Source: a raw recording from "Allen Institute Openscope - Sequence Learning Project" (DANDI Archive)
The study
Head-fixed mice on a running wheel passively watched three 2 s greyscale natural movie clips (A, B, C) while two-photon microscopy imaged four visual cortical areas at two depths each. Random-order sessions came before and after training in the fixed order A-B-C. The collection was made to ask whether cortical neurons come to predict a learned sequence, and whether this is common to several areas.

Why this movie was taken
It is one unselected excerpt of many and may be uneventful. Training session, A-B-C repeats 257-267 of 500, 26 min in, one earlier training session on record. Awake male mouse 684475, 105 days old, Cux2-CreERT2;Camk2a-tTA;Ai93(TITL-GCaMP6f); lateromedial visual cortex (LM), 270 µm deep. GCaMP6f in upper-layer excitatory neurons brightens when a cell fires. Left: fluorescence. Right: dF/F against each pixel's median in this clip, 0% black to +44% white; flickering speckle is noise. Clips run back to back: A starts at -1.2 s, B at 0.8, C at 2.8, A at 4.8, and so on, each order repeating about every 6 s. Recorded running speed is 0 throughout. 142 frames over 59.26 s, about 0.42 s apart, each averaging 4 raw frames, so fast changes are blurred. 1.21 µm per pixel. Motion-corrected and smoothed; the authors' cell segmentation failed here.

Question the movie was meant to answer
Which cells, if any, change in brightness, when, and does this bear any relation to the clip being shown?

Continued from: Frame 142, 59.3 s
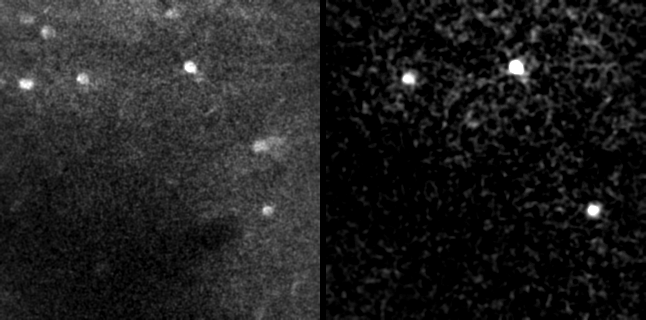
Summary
Upper-layer LM neurons combine input from primary visual cortex with local and feedback signals. When one spikes, calcium enters and GCaMP6f brightens, then dims as calcium is cleared. For 59 s most visible neurons stayed near baseline, while scattered cells gave short bursts. The upper-middle neuron fired within A or around the C-to-A change (peaks at 0.4, 5.5, 29.0-30.7 and 59.3 s), but also in C (21.9-22.3 s). A separate central neuron fired around three A onsets (10.9, 17.2, 47.1-47.9 s) and in C (21.4, 57.6 s). The first right-hand neuron fired at 8.0, 20.2 and 28.6 s, then in a long burst from 34.5 s; a structure just above it took over at 37.4 s and cleared by 39.1 s. A small upper-left neuron fired late in B at 8.4, 38.7, 44.6, 50.4 and 56.7 s, and weakly at 14.3 s. A vessel-shadowed neuron rose at 40.3 s and declined over 2 s. The brightest left-hand body stayed almost steady. At 10.1, 35.3 and 37.4 s several structures and the local background brightened together. Resting bodies did not dim then, so shared firing is likelier than movement in depth.

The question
Partly answered, and positively for one cell. Several cells clearly brighten, mostly one or two at a time. The small upper-left neuron rose 1.5-1.9 s into B on six of ten presentations, including the last four, and clearly at no other time. Randomly rotating the timing within each repeat matched this in about 3 of 10,000 trials (about 0.005 after allowing for the 16 sources tested). The upper-middle and central neurons lean toward the C-to-A change, but not beyond chance once that many sources are considered. The right-hand neuron fired in more than one clip. Fixed order cannot separate late-B content from anticipation of C in this excerpt. In a random-order recording of the same field four days later, a source at the matching place, probably the same cell, rose near the end of three of seven B clips. It did so in that window of none of 22 A, C or grey presentations. One of those B clips was followed by B, not C, which favours B content.

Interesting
1. The late-B neuron fires on two of the first six B clips, one of them weakly, and on all of the last four. I am confident of its late-B timing, unsure of the change, which could reflect excitability, attention or chance. It probably also fired near the end of five of ten B clips on the first training day, so the timing need not have been learned over several sessions. Other mouse visual neurons also fire in particular movie segments (PMC10619982). Test: score every repeat of all sessions at full frame rate, alongside pupil size, and ask whether the response shifts earlier with training or persists when B is not followed by C.

2. The oblique process above the right-hand pair brightened at 10.1, 37.4 and 39.9 s and was near its median between. It is probably a dendrite with its own calcium events; a process crossing the focal plane is less likely, since resting bodies stayed in focus. Confidence is low to moderate. Test: image several depths quickly, with a calcium-independent red label, and trace it to its cell body.

3. The brightest left-hand body is filled and nearly steady, whereas the central-left cell at 19.8 s is a ring with a dim nucleus. Cortical neurons with GCaMP in the nucleus respond more weakly in other work (PMC9699699), but small size, focus or autofluorescence could mimic filling here. Confidence is low to moderate. Test: a depth stack, nuclear stain and evoked responses.

